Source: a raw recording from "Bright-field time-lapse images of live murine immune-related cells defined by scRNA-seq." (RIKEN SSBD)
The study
Single live mouse cells were filmed in bright field, then isolated by an automated cell picker and profiled by single-cell RNA sequencing, which gave each cell its type. One set covers three cell lines (T cell, leukemia, hematopoietic progenitor), the other primary blood CD4+ T, CD8+ T and B cells.

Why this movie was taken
It is one of many recordings in a collection pairing live-cell images with sequencing-defined types; it was not chosen for any event. The cell was assigned to the T cell line; the three lines were apparently imaged as a mixture (inferred from the file name). No treatment, stimulus or control is recorded; medium, temperature and substrate are unknown. Single panel, greyscale transmitted light, 20x objective, one focal plane, no fluorescent marker: brightness is optical contrast and depends on focus. 30 frames, 1 min apart, 0 to 29 min. The field is a 32 x 32 µm crop, apparently re-centred on the cell in each frame, so travel across the dish cannot be read. Frames were enlarged fourfold from 100 x 100 px (0.32 µm per original pixel; 0.08 µm as shown), so fine detail is limited. Contrast is fixed; no frames were dropped or averaged.

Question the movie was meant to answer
What do the outline, surface and internal texture of this cell look like over 29 minutes, and do they change?

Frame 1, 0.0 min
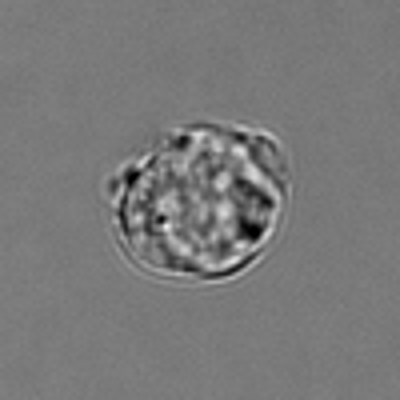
This is a single mouse T-line lymphocyte, a proliferating cell that normally grows unattached or only loosely attached. In lymphocytes generally, a large nucleus fills most of the cell, and the thin surrounding cytoplasm holds mitochondria, vesicles and lipid droplets. An actomyosin cortex under the membrane sets the outline: its tension rounds the cell, while local actin polymerisation pushes out ruffles and local cortical weakening or detachment lets pressure inflate blebs. With no stimulus recorded, the movie probes baseline behaviour: whether this surface and interior are static or constantly remodelled over half an hour.

At the start the cell appears intact, with a continuous refractile boundary, and is about 13–14 µm across, much larger than a resting blood T cell (roughly 6–7 µm) and in keeping with a cycling line. Its cortex is not uniformly rounded. One long arc is smooth, but a low, pale, granule-poor bulge lies outside the main body on one shoulder, and a smaller knob projects from the opposite flank. These are probably a bleb or ruffle and a short protrusion; one frame cannot separate them. The interior is coarsely granular, with dense spots near the margin that could be vesicles, lipid droplets or clustered organelles. No nuclear border, mitotic plate or cleavage furrow can be made out, so cell-cycle stage stays open.

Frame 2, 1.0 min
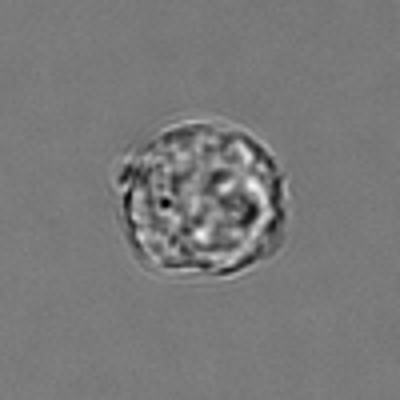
The T cell is actively reshaping its cortex: within a minute the pale shoulder bulge has largely gone and that margin has rounded up, while a lower, granule-poor bulge now sits further along the same flank. Either the first bulge was retracted and a second formed, or one bulge travelled around the edge; one-minute sampling cannot separate these. In other cells, blebs swell for about 10–30 s, then reform an actin cortex and are drawn back over 1–2 min, probably by myosin (PMC4632591). Losing a whole bulge within a minute is at the fast end of that range, so blebbing fits, though a ruffle could be as quick. The opposite knob persists in altered form near its old position, which argues against simple in-plane rolling of the whole cell.

Inside, a compact dense granule, probably the same one, lies about 1 µm from its earlier place, and the dense patch by the bulging flank has shifted similarly and shrunk. Because they moved the same way, cell movement or re-centring may contribute, so directed transport is not shown. Overall size is little changed.

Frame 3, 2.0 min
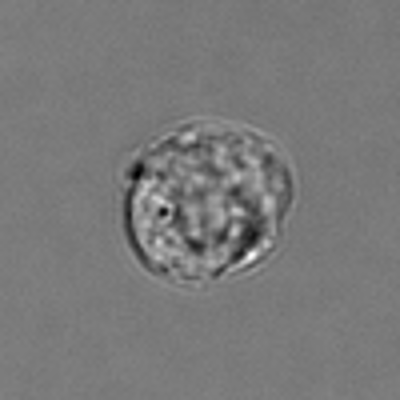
The T cell keeps remodelling its cortex and has moved its main bulge again. A broad, pale lobe about 5 µm long now swells from the flank, ending in a sharp notch, while the low bulge seen a minute ago just beyond that notch has been reduced to a thin, bright rim. The new lobe lies back toward the first bulge's shoulder, which weakens the idea of one bulge travelling steadily around the edge; repeated local bulging and retraction along a weak stretch of cortex is more likely. Its smooth, granule-poor contents suggest a bleb, with the cortex yielding to pressure, but a ruffle remains possible.

On the opposite side, the knob has drawn in to a compact dense spot almost flush with a now smooth margin, so it was probably retracted or folded against the body. The dense granule shifted about 0.7 µm and the dense patch roughly twice that, so re-centring alone cannot explain both; internal rearrangement, cell tilt or a focus change could.

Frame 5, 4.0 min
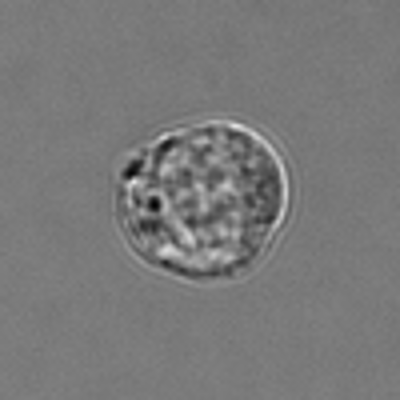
The T cell has smoothed the flank that was bulging and shifted its outward remodelling to the opposite side. By 3 min the pale lobe and its sharp notch had been absorbed into a nearly round margin, and only a shallow dent remains near there now. A bleb regaining its cortex and being pulled in by myosin would explain this, though ruffle collapse is not excluded.

Between 3 and 4 min, the knob's flank swelled into a low shoulder, with a dense spot near the knob's earlier site. The knob was therefore probably folded down or out of focus at 2 min rather than fully withdrawn. Unlike the pale lobe, this shoulder region contains granular cytoplasm, including the compact dense granule, so it may be a broader cytoplasmic bulge or early polarisation. A curved boundary beside the granule, partly traced by a pale bar, could mark the nucleus or a fold; focus may also have shifted. The cell is slightly elongated but similar in overall size.

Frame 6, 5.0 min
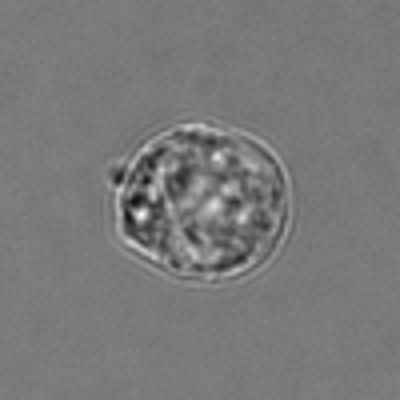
The T cell has smoothed out the step between its granular shoulder and the main body without becoming rounder: the outline remains slightly longer along the knob axis, and its asymmetric interior is now clearer. The pale boundary that was a short bar now runs about 7-8 µm as a gentle curve, separating a crowded crescent of cytoplasm up to about 3.5 µm deep from the rest of the cell. This strengthens the reading that it is the nuclear edge, with organelles gathered in the wider cytoplasm to one side, as is common in lymphocytes; a membrane fold remains possible.

The knob persists as a roughly 1 µm dense tip outside the smoothed margin, so it is probably a small protrusion or attached particle rather than part of the shoulder. Beyond it, the margin has straightened into a blunt corner, suggesting local cortical tension or contact with the substrate. The compact dense granule can no longer be identified confidently: bright spots have appeared in several places, so a focus change or cell tilt may explain much of the altered texture.

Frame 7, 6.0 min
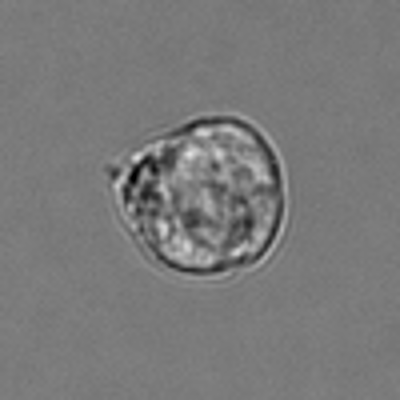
The T cell has polarised into a teardrop: the flank bearing the knob has drawn out into a taper, while the opposite side stays broadly rounded. The blunt corner beyond the knob has been smoothed into one side of the taper, and the margin on the other side has flattened and turned slightly inward. The knob now sits at the tip, with the densest cytoplasm packed just behind it and the presumed nuclear region filling the wide end.

In migrating lymphocytes, myosin contraction forms a rear uropod with organelles behind the nucleus, so this could be a uropod-like pole. Pulling on an adhesive tether at the knob could give the same shape, and because travel cannot be read, front and rear are unproven. A new shallow notch near the wide end suggests a small bulge beside it.

The whole rim has darkened and the nuclear boundary has faded, probably through focus, so the granule changes are uncertain; the altered outline is not explained by focus alone.

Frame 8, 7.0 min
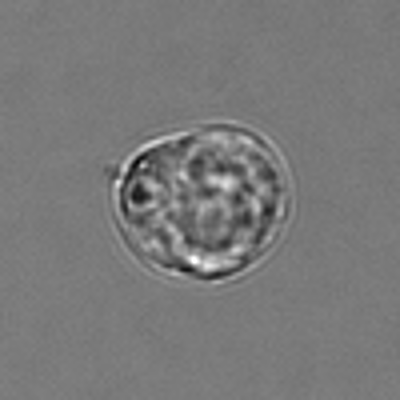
The T cell has relaxed its teardrop within a minute, so the uropod-like pole was short-lived. The tapered flank has filled out into a broad, convex shoulder and the inward-turned margin beside it now bows outward, leaving a smooth oval of similar overall size. A drop in local myosin tension, or cytoplasm pushed back into the pole, could do this. The knob remains just outside that pole, fainter, so it is probably a persistent protrusion or attached particle that did not need a taper to hold it. The shallow notch at the wide end has also smoothed away, while a blunt corner has formed nearby.

The cell still keeps its asymmetric layout. A rounded, mottled region, probably the nucleus, fills the wide end behind a partial pale border. In the cytoplasm of the former taper, the crowded dense material has given way to one compact spot about 1.5 µm across, perhaps a vesicle, lipid droplet or organelle cluster. The rim has thinned, suggesting a focus change, so clustering of organelles is not shown.

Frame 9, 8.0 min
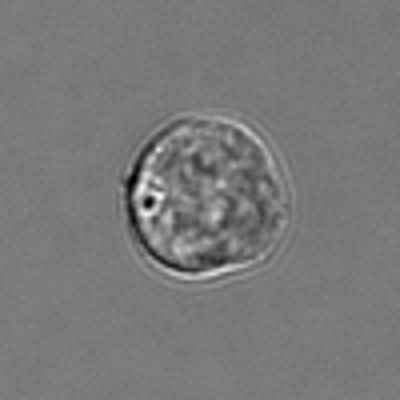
The T cell has pulled in its former taper and rounded up on that side, completing the retreat from the teardrop. The cell has shortened by about 1 µm along the old taper axis and widened slightly across it, so the cortex has redistributed cytoplasm with little change in projected size. Renewed cortical tension around that pole could do this, though a tilt of the cell would look similar. The knob now lies almost flush with the margin, either drawn in or folded against it.

At the opposite end, the flank has flattened to a slight inward curve beside a broad, low lobe with mottled contents. Cytoplasm displaced from the shrinking pole may have filled it, or the neighbouring cortex may have tightened.

The compact dense spot, probably the same one, still sits about 1.5 µm inside the knob-side margin, suggesting that it moves with that cortical region. Its sharper, haloed look and the lost nuclear border probably reflect focus.

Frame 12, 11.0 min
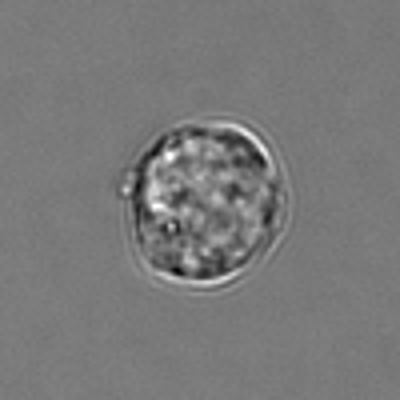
The T cell has gone through another quick round of cortical folding and recovery, ending with its notch closed and its overall size unchanged. At 9 min the body was squeezed to about 12 µm across, while a pale, granule-poor lobe about 5-6 µm long bordered a deep notch on the flank away from the knob. By 10 min the notch had opened out; now that flank is nearly smooth, apart from a low blunt corner. This repeats the earlier bulge-and-retract cycle. Local cortical contraction beside a bleb, followed by myosin-driven recovery, would fit, but a ruffle or fold remains possible.

The knob again stands clear of the margin, so its flush position at 8 min was not lasting withdrawal. Both it and spots in the nearby cytoplasm alternate between dark and bright, consistent with refractile structures crossing focus; the earlier "dense" label was therefore too strong. A bright-centred ring now lies about 2.5 µm inside the margin. If it is the former compact spot, that spot is not fixed to the cortex.

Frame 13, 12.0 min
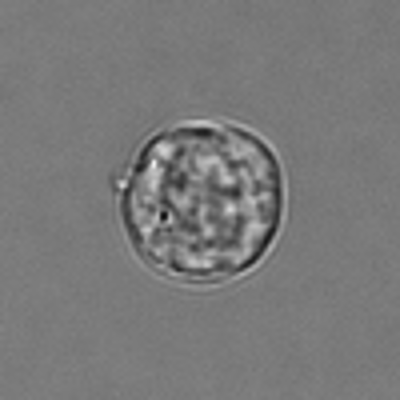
The T cell has finished rounding up: the blunt corner on the flank away from the knob has been absorbed, leaving an almost circular outline about 13 µm across. Fairly even cortical tension would give this shape, so it probably marks a quiet spell between bulges rather than mitotic rounding, since no mitotic plate or furrow can be made out. One small step in the rim, where two arcs of the margin meet, borders a paler, granule-poor strip; it could be a low new bulge or a leftover fold.

The knob stays at the margin. The bright-centred ring has become a dark point with a bright halo, as expected of one small refractile body, perhaps a lipid droplet or vesicle, crossing focus. It shifted about 1 µm, the knob about half that in the same direction, and it remains roughly 2.5–3 µm inside the margin, so transport is not shown. The more even rim and altered texture also fit a focus change or tilt.

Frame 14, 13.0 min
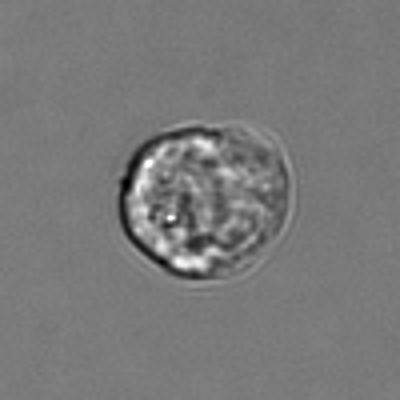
The T cell has broken its even roundness within a minute and now has two unlike sides, so any quiet spell was brief. On the side away from the knob, the margin has become thin and low in contrast and bows out. The cell is about 0.8 µm longer along the knob axis and slightly narrower across it. This broad cap begins at the small rim step seen a minute ago, so that step was probably the edge of a growing bulge rather than a leftover fold. Local cortical yielding or a thin, spreading lamella could form the cap, although cell tilt would also make the two rims differ. A pale curved line about 2 µm inside the cap may mark the nuclear edge or a fold.

The knob lies nearly flush again. It has turned dark while the refractile body, shifted about 0.5 µm, has turned bright. These opposite reversals suggest that the two sit at different heights, so much of the texture change is probably focus or tilt.

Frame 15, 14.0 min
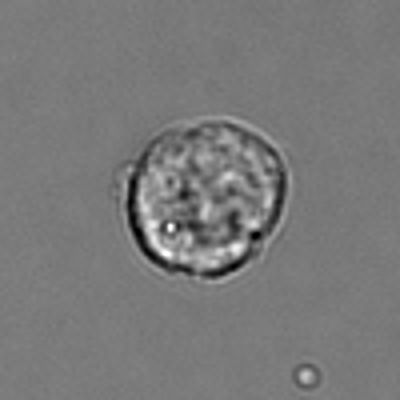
The T cell has drawn in its broad cap within a minute and is nearly circular again. It has shortened by about 1 µm along the former cap axis, to roughly 12.6 µm across. The cap's thin, low-contrast margin has become a darker, steeper-looking rim, as expected if a bleb regained its cortex and was pulled in by myosin; a collapsing lamella or cell tilt would look similar.

Recovery is uneven. A sharp notch with a dark point now cuts the margin beside the retracted cap, with a pale, granule-poor strip bridging it outside. It lies near one end of the pale curved line seen a minute ago, now gone, so that line was more probably a membrane fold than the nuclear edge.

The knob has reappeared as a pale tip just outside the margin, with a faint film alongside that could be a thin ruffle. The refractile body stays bright and roughly 2.5–3 µm inside the margin, so no directed transport is shown.

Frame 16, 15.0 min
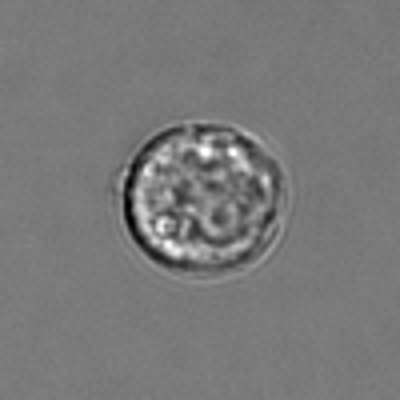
The T cell has eased open the sharp notch on the flank away from the knob, leaving a thin, granule-poor strip about 3 µm long against the body. The strip lies where pale material bridged the notch a minute ago, so it is probably a shallow bleb or membrane fold being laid back onto the cortex. The margin beyond it is again faint and slightly flattened, so this flank has not settled after retracting its cap. The knob-side arc stays smooth, with the knob nearly flush.

The dark rim spans about 1 µm less along one axis, but the outer halo has hardly moved, so focus may account for the apparent contraction. The refractile body has changed from a bright point to a small ring in place, also as expected from focus.

Deeper in, a curved dark band about 2 µm inside the margin has persisted through this change and now partly encloses a pale ring with a dark centre. It may be part of the nuclear border, perhaps with a nucleolus, though a large vesicle is possible.

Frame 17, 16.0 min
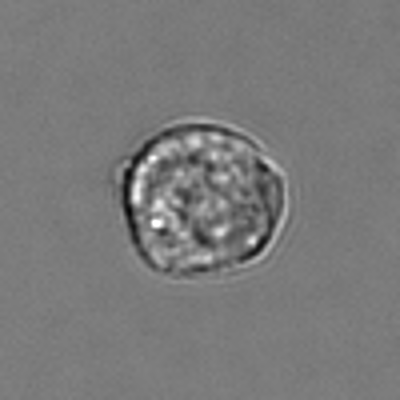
The T cell has laid its thin strip back against the body and pushed out a new shallow bulge just beside it, so this flank away from the knob remains its most active cortex. The new cap is about 5–6 µm long and little more than 1 µm deep. It begins at a sharp step in the rim and has smooth, granule-poor contents. A dark curved line crosses its base where the body margin would otherwise run. In other cells, a bleb's membrane lifts off and briefly leaves the old cortex beneath it; this line could be such a remnant, which modestly favours a bleb over a ruffle, though an overlapping fold could look the same.

The margin below the cap has flattened and a blunt corner has formed on the knob side, as uneven cortical tension would produce. The knob again stands slightly clear. The refractile body, once more a bright point, sits about 0.8 µm nearer the margin, but tilt could explain that. The pale ring has broken up while part of its dark border remains, weakening the nucleolus reading.

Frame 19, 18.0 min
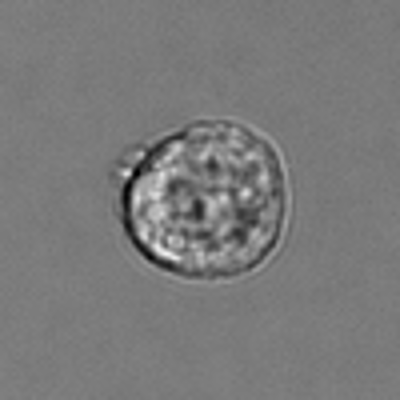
The T cell has absorbed its shallow cap and started another low bulge on the neighbouring flank, so its cortex still yields in turn rather than settling. At 17 min the cap's basal line had vanished and mottled cytoplasm filled a blunt, drawn-out end, lengthening the cell to about 13.5 µm. This fits a bleb merging with the body after its old cortex broke down, though the line could equally have been a fold that flattened. By 18 min that end has rounded up, while a thin-rimmed bulge begins at a step where the dark rim stops.

Beside it, the knob's flank has flattened. The knob now shows two bright points about 2 µm apart with faint material between them, favouring a small membrane fold or group of protrusions over a single attached particle.

The refractile body, probably the same one, moved about 2 µm by 17 min, further than the knob, keeping its depth beneath the margin. Cytoplasmic flow or transport is possible, but tilt is not excluded; its later ring form fits defocus.

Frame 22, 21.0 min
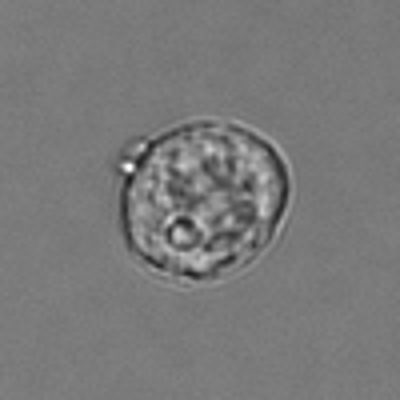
The T cell has absorbed one bulge, briefly become nearly round, then let its cortex yield again elsewhere. By 19 min the bulge beyond the knob had smoothed away while the flank below the knob flattened; the next minute restored that curve. Now the opposite flank forms a blunt corner, and beside it a low, granule-poor strip lies outside a displaced dark segment of rim, probably a shallow bleb or fold.

At 20 min a dark curved border, about 5 µm along each arm, separated the interior from wider granular cytoplasm on the knob side. It was probably the nuclear edge, but has lost its clarity. At its former bend sits a pale-centred ring about 2.5–3 µm across, perhaps a vacuole or macropinosome. It could instead be a nuclear fold, or the refractile body defocused; its sudden appearance does not show that it formed now.

The knob's two bright points keep their 2 µm spacing, so they probably belong to one stable structure, weakening a rapidly changing ruffle but not excluding attached particles.

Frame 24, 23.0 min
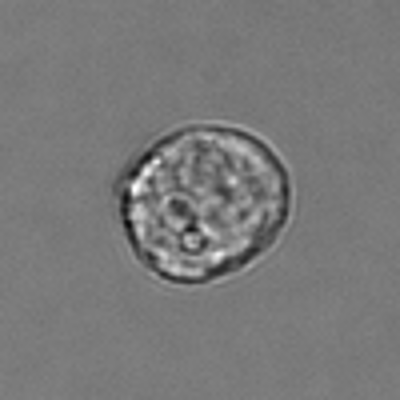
The T cell has pulled its last shallow bulge back into the body but has not rounded that flank. By 22 min the pale strip had gone, leaving a thick, dark, slightly inward-curved rim; a minute later this stretch is nearly straight. A bleb drawn in by local actomyosin tension would leave this shape, though a folded or tilted margin could too.

At the knob, the two bright points stayed clear of the edge until 22 min. Now a bright line about 3 µm long lies just inside a continuous dark rim, with only a faint shadow outside. The structure has probably folded over or against the cell, or tilted with it; contrast reversal through focus is possible, and uptake is not shown.

The pale-centred ring has persisted, favouring a real vacuole or droplet over a nuclear fold. Its drop from about 2.9 to 2 µm by 22 min, then little change, fits defocus at least as well as shrinkage. A separate round body with a dark centre now lies beside it, probably at another height.

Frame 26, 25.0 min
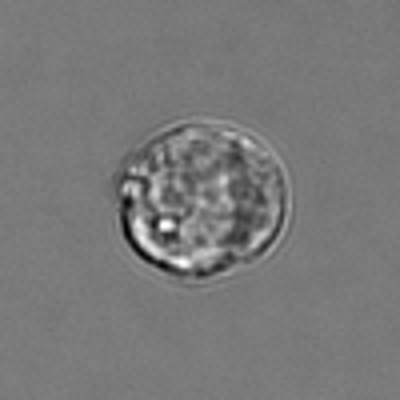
The T cell has rounded out its straightened flank and then creased it again, so the same stretch of cortex keeps yielding. The flank was evenly convex by 24 min; a minute later a notch cuts it, separating a heavy-rimmed arc from a thin-rimmed side crossed by a dark band about 7 µm long. The band could be the base of a broad bleb, as proposed at 16 min, but the cell has not lengthened, so the nuclear edge, a fold or tilt are equally likely.

At the knob, the bright line broke into separate points and then into a small loop about 2 µm across, set into the margin behind a dark curve. A folded protrusion or tiny lobe would look like this; engulfment is not shown.

The pale-centred ring widened to about 2.5 µm, then became a compact bright spot. This repeats the refractile body's focus cycle, so the 23 min case for a vacuole now looks weaker than that for a small droplet or vesicle. It shifted about 2.4 µm, far more than the knob, at similar depth beneath the margin; cytoplasmic flow or tilt could explain this.

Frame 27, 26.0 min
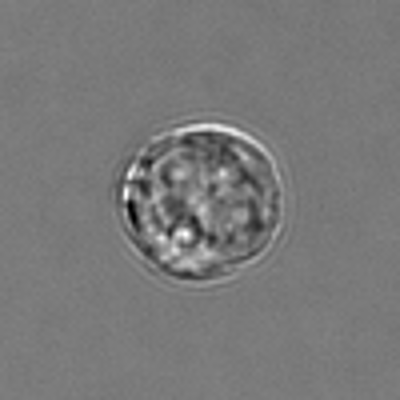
The T cell has eased out its latest crease within a minute and returned to a nearly round, slightly more compact outline, about 12.5–13 µm across. Only a gently flattened stretch with a pale strip outside a thin dark line remains where the notch was. Renewed, more even cortical tension would do this, but the heavy rim has thinned and the opposite rim has brightened, so focus or tilt may account for the small size change.

The dark band survives in pieces although the notch has opened and no bleb has grown, so the bleb-base reading is now less likely. With a new pale arc on the knob side, it loosely frames a region about 8 µm wide, probably the nucleus.

The knob's loop has become two bright segments almost 2 µm apart, flat on the margin, again favouring one persistent two-part structure. The refractile body has shifted about 1.6 µm at similar depth and gained a hook-like ring; flow, tilt and defocus remain possible.

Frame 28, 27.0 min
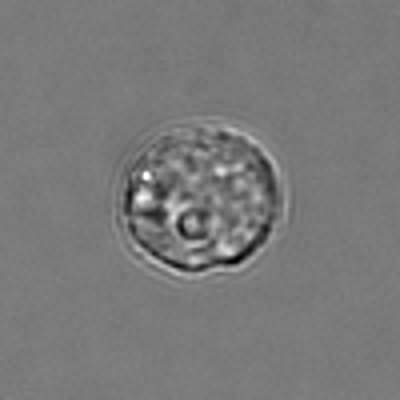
The T cell has creased the same flank away from the knob again, so a minute of near-roundness did not settle this cortex. The flattened stretch with its pale strip has become a shallow dent between two convex, dark-rimmed arcs. Local actomyosin tightening, or a small fold drawn in as a bulge retracts, would fit. The cell has become less round, about half a micrometre narrower across the dented flank, but its length along the knob axis and its overall size have hardly changed, so this is a local change of shape rather than compaction. The possible nuclear frame has also faded.

At the knob, the two bright segments have become a sharp point and a broader patch, still nearly 2 µm apart but about 1 µm inside a dark margin. The paired structure has probably folded over the cell or tilted with it, as at 23 min; uptake is not shown.

The refractile body has moved about 1 µm, to roughly 3.5 µm inside the margin, and become a dark, pale-centred ring about 2–2.5 µm across, with faint arcs nearby. This favours one small droplet or vesicle out of focus rather than a growing vacuole.

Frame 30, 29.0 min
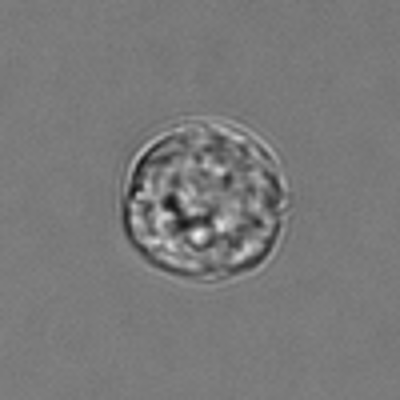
The T cell stretched into an oval and rounded up again within two minutes, so remodelling involved the whole cortex as well as local creases. At 28 min it was about 13.5 µm along the knob axis and 11 µm across; it is now nearly circular, about 12.5 µm. Transient actomyosin tightening around its waist could squeeze cytoplasm toward both ends, but tilt of a non-spherical cell would look similar. The dent has filled out, while a small notch opposite the knob now borders a thin, granule-poor strip, probably another shallow bleb or fold.

The knob's paired points survived until 28 min; only a jagged step in the rim marks their site now, and their fate is unclear. The refractile body changed from ring to bright spot and shifted about 1 µm, consistent with defocus plus slight movement or tilt.

Over 29 minutes, this cell repeatedly bulged, creased and recovered without stable polarisation or visible division. Its outline clearly changes; much of its internal flicker may be focus.

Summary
This T-line lymphocyte behaves as a pressurised cell within a contractile cortex. In such cells, actomyosin tension rounds the body, while local yielding or actin-driven protrusion deforms it. Here the cortex never settled for more than about a minute. Pale, granule-poor bulges, probably blebs, formed and were drawn in at 0–3 min, and a deep notch and lobe at 9 min were nearly gone by 11 min. Blebs elsewhere swell for 10–30 s and retract over 1–2 min (PMC4632591), so one-minute frames would catch them only in part. At 6 min the cell briefly became a teardrop with the knob at its tip and dense cytoplasm behind it; this relaxed by 7 min. It was almost circular at 12 min, capped by a thin-rimmed bulge at 13 min and rounder again, though notched, at 14 min. Further shallow bulges and creases followed at 15–27 min, then an oval at 28 min that rounded by 29 min. Projected size stayed near 12–13.5 µm, with no visible division or lasting polarity. Myosin recovery is inferred, and ruffles, folds or tilt could explain some events.

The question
The movie answers this partly. The outline clearly changes: compare the bulged cell at 0 min, teardrop at 6 min, capped cell at 13 min and near-circle at 29 min. These shapes are too different for focus alone, although tilt may contribute. Other T-line cells in this set range from almost steadily round (plate2_86) to more strongly elongated and notched than this one (plate3_62), so such remodelling is within the line's range but not constant. The surface is mostly smooth, interrupted by low bulges, notches and a knob that resolves into paired points by 18–21 min.

The interior is coarsely mottled, with a refractile body appearing as a point or ring (13, 21, 29 min). Its texture changes, but real organelle movement cannot be separated from focus or tilt in one plane. The nuclear edge was glimpsed only intermittently, so nuclear shape and cell-cycle stage remain unanswered.

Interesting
1. The clearest notches and creases fell on the side away from the knob (9, 14, 25, 27, 29 min), but they were scattered over more than a quarter of the circumference. The outline as a whole moved about 0.3 µm per minute on both the knob side and the opposite side. One persistently weak patch of cortex is therefore not shown; a broad region of weaker membrane–cortex attachment is possible. Confidence is low for the bias and for its cause, as tilt blurs position. Image membrane, F-actin and phosphorylated ERM proteins in 3D, then inhibit myosin II.

2. The knob persisted until about 28 min and formed the teardrop's tip at 6 min. It could be a stable protrusion, an adhesive tether or an attached particle; the teardrop may be abortive uropod formation. Confidence is high for persistence and low for identity. Label membrane, CD44 and the microtubule-organising centre, and track travel in uncropped movies.

3. A refractile body, probably the same one although it was lost at 19–20 min, shifted up to about 2 µm between observations, often more than the knob. It lay anywhere from about 1 to 3.5 µm inside the margin, so it is not fixed to the cortex. Another T-line cell (plate3_62) carries a similar dark or bright-centred point that also moves about. It may be a lipid droplet or vesicle carried by cytoplasmic flow. Confidence is moderate for one body and low for transport. Use neutral-lipid and endosome dyes with fast z-stacks.

